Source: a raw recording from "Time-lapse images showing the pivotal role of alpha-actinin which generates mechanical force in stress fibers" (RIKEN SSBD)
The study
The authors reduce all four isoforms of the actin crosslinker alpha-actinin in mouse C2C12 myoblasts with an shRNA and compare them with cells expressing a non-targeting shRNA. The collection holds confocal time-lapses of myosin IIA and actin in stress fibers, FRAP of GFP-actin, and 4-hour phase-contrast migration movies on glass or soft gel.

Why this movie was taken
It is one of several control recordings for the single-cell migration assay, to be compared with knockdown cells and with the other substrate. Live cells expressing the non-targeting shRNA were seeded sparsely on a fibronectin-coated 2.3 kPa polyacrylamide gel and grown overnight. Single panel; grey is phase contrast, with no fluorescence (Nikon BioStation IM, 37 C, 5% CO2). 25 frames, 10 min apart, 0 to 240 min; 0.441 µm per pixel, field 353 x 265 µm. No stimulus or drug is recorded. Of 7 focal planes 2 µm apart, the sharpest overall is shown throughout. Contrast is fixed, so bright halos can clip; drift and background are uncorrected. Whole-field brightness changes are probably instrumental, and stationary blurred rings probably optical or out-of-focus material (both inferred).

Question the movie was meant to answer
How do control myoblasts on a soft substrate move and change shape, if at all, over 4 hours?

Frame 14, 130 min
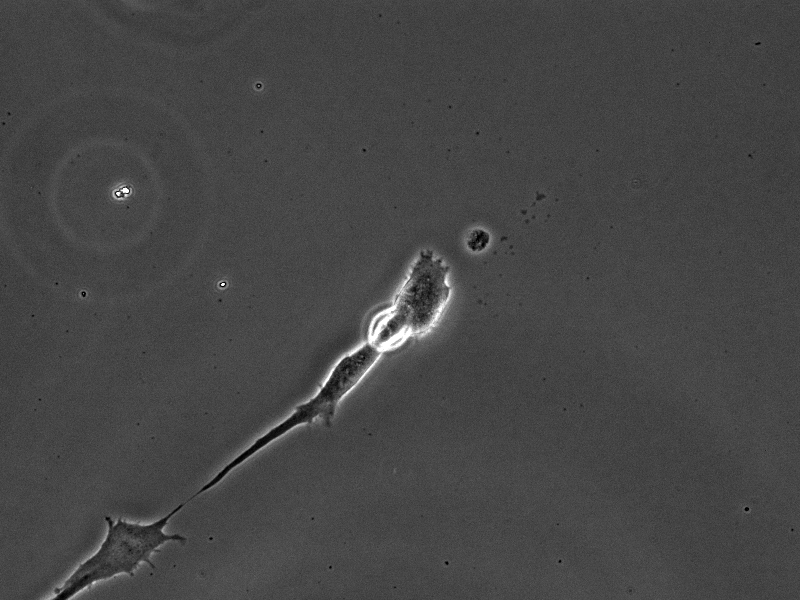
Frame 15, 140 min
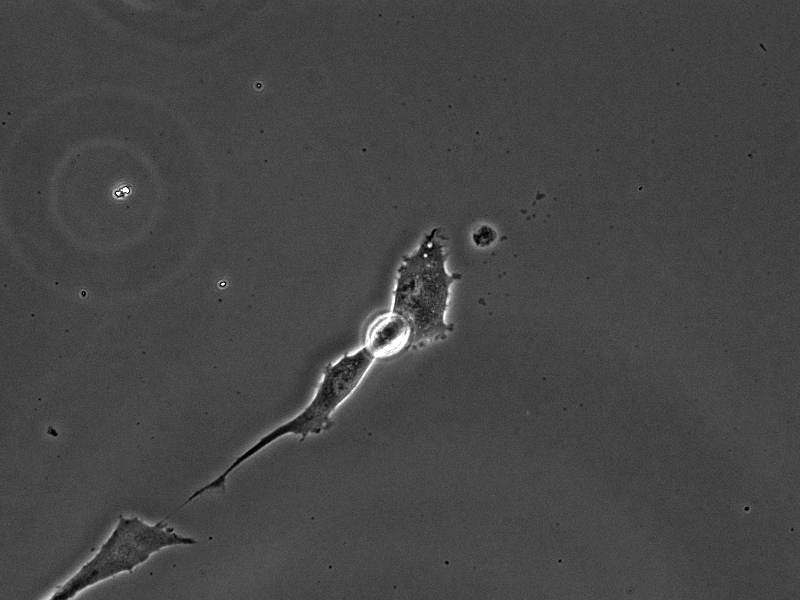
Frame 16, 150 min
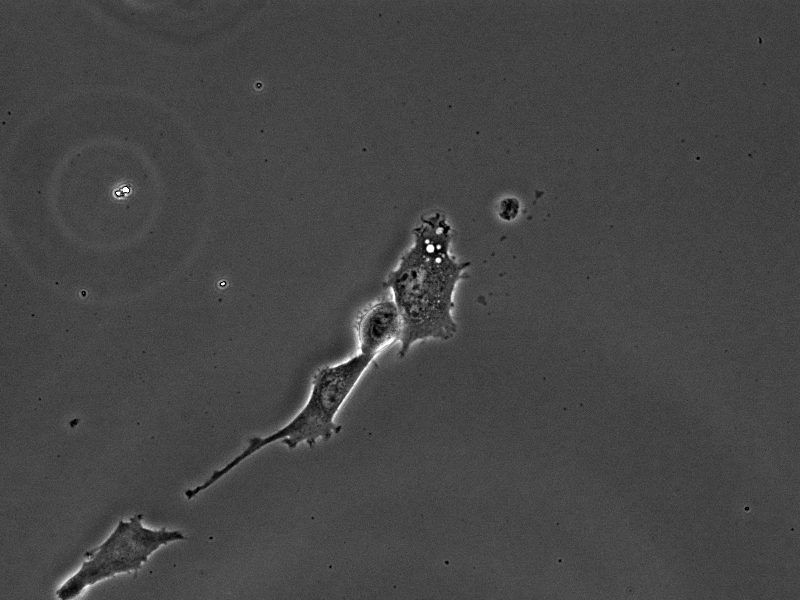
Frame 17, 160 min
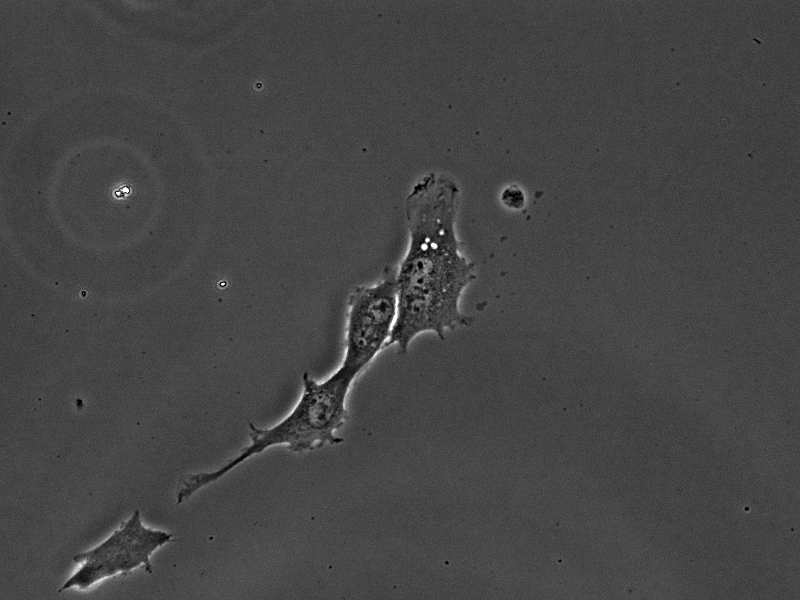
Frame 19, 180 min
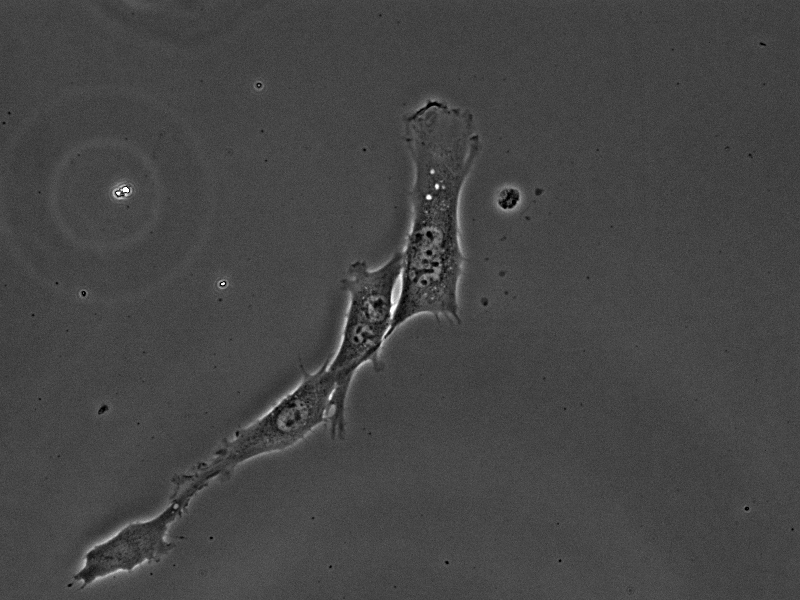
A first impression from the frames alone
Nucleus-free tail fragment separates and is then apparently regained by the tail daughter. Seen: the strand thins at 140 min. By 150 min there is an empty gap and the tail process ends in a dark bulb, while the widened end is a spiky island with no clear nucleus. At 170 min the forked process sends a thin thread to it, at 180 min there is a narrow neck, and by 190-200 min a smooth, seamless process. Known: anucleate cytoplasts can stay spread and motile for hours, and myoblasts have membrane-fusion machinery, although fusion normally follows differentiation. Inference: a severed piece of the mother may have been recovered by fusion. An equally serious alternative is that a nanotube too thin for phase contrast never broke and simply refilled.

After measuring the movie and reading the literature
Daughter cell rejoins mother's nucleus-free tail piece
In one dividing muscle precursor cell, a nucleus-free piece of the mother's tail stood visibly apart in two frames and then became part of one smooth outline with a daughter cell; whether it had truly been cut off, and whether membranes then fused, was not tested.

The tests that would prove the claim were not available: no membrane, cytoplasm or DNA label, no photoactivation, and one event only. Severing and fusion are therefore inferences.

What is seen: a control C2C12 myoblast on soft gel divides while its long tail stays spread. The tail's far end broadens into a flat, spiky pad as the strand joining it to the cell body thins. At 140 min a faint thread remains. At 150 and 160 min none is visible and the pad lies apart, with no nucleus. At 170 min a thin extension reaches toward it; at 180 min a neck joins them; from 190 min they share one smooth outline.

The detector finds the strand at 130, 140 and 170 min (z -10, -5, -11) but nothing beyond background at 150 and 160 min (p 0.08-0.22). Injected threads two-thirds as dark as the 140-min thread are recovered in 98-100% of trials, those under half as dark in about 70%. So the thread broke or became much thinner. Against this, a cruder path test was marginal at 150 min, and the detector missed a thread visible by eye in another movie (0204_9 frame 19).

The counts are modest. Across six movies three tails visibly separated and one of three rejoined; after a division, one of two. In knockdown 0207_11 the fragment stayed apart for the last 30 min. In control 0207_15 a tail refilled along a thread that stayed detectable, which makes refilling a real rival.

After contact the old fragment narrows into the daughter's taper, roughly 500 to 120 square micrometres, with no border visible by eye. The quantitative border test was uninformative, and one sister contact also lacks a bright slit, so adhesion without fusion remains possible.

Processing matters: only one of seven focal planes is shown, every 10 min, as video. A tether lifted out of that plane, or faint detail lost in encoding, could make a false gap; the injected threads do not test this. The rejoined outline itself is too large and lasting to be a processing effect.

I put severing followed by fusion at about 42%, a hidden tether at about 36%. The nearest paper opened (PMC7614879) has daughters reoccupying the mother's footprint along retraction fibres that can be severed; a pinched amoeba that rejoins without being cut (PMC4552846) is the caution. What would be new is a daughter regaining a severed maternal fragment; none of the searches returned that.

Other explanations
1. A tether below the phase-contrast limit never broke and refilled (about 36%). FOR: same contact point; tethers shallower than about half the 140-min thread often escape the detector; 0207_15 shows refilling along a thread. AGAINST: that thread stayed visible in all four frames tested, this one did not; the fragment corner it ended on had withdrawn.
2. Separation real, but the pieces only adhere or overlap (about 17%). FOR: flat contacts can lack a visible border in phase contrast; the narrow contact between the middle and tail-side sisters shows no bright slit at 160 min; the border test was uninformative. AGAINST: seamless texture and smooth common edges for 50 min, and collapse of the fragment into the taper. The bright slit between the upper and middle sisters (row maximum 182 falling to 61 grey levels) is a gap between cells and so only a weak control.
3. Engulfment (under 3%): no cup or vacuole seen.
4. Focus, drift or splice artefact (about 2%): neighbouring dust stays sharp.
5. Fragment from another cell: it runs out of the field until about 150 min, but is continuous with the mother from frame 1; low, not excluded.

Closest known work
Nearest opened: PMC7614879 (passages read): daughters respread along retraction fibres to reoccupy the mother's footprint, and Ras activation severs those fibres. Same: post-mitotic return along the mother's track, fibres breaking. Left as new, if real: a large nucleus-free piece of the mother visibly apart and then regained by a daughter.
PMC4552846 (passages read): Dictyostelium halves pinched by a microneedle rejoin; the authors say the cell was not actually cut. Same: an apparent separation reversed, which supports the hidden-tether rival. Differs: mechanical pressing, amoeba, no division.
PMC10167995 and PMC7255867 (not opened; abstract openings): regenerative axonal fusion in C. elegans. Same: a severed process rejoins its own distal piece by regrowth. Differs: laser-cut worm neurons.
Lead recalled, not found in checks: self-contact elimination by membrane fusion in mammalian cells (Sumida and Yamada); unverified, would lower the novelty.

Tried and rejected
Least-cost path across the gap: confounded by halos and off-strand endpoints; marginal at 150 min (4.8%), negative at 160 min; replaced by the straightened-band detector. Fixed-line ridge search: best -2.3 and -2.0 at 150 and 160 min against null means -2.2 and -2.4, no thread, but it scored the 130-min strand only -1.8, so it fails its positive control. Axial test for a residual border: excursions in the junction zone as large as elsewhere; uninformative, and neither supports nor excludes a border. Automated areas: merged halos, not used. Null windows for 0207_15 in a check overlapped cells (p 0.16-0.44 for a plainly visible thread) and were redone on empty ground. Bright vesicle at the neck moving toward the nucleus at 180-210 min: it appears at the neck, not inside the fragment, so it does not show transport across the junction.

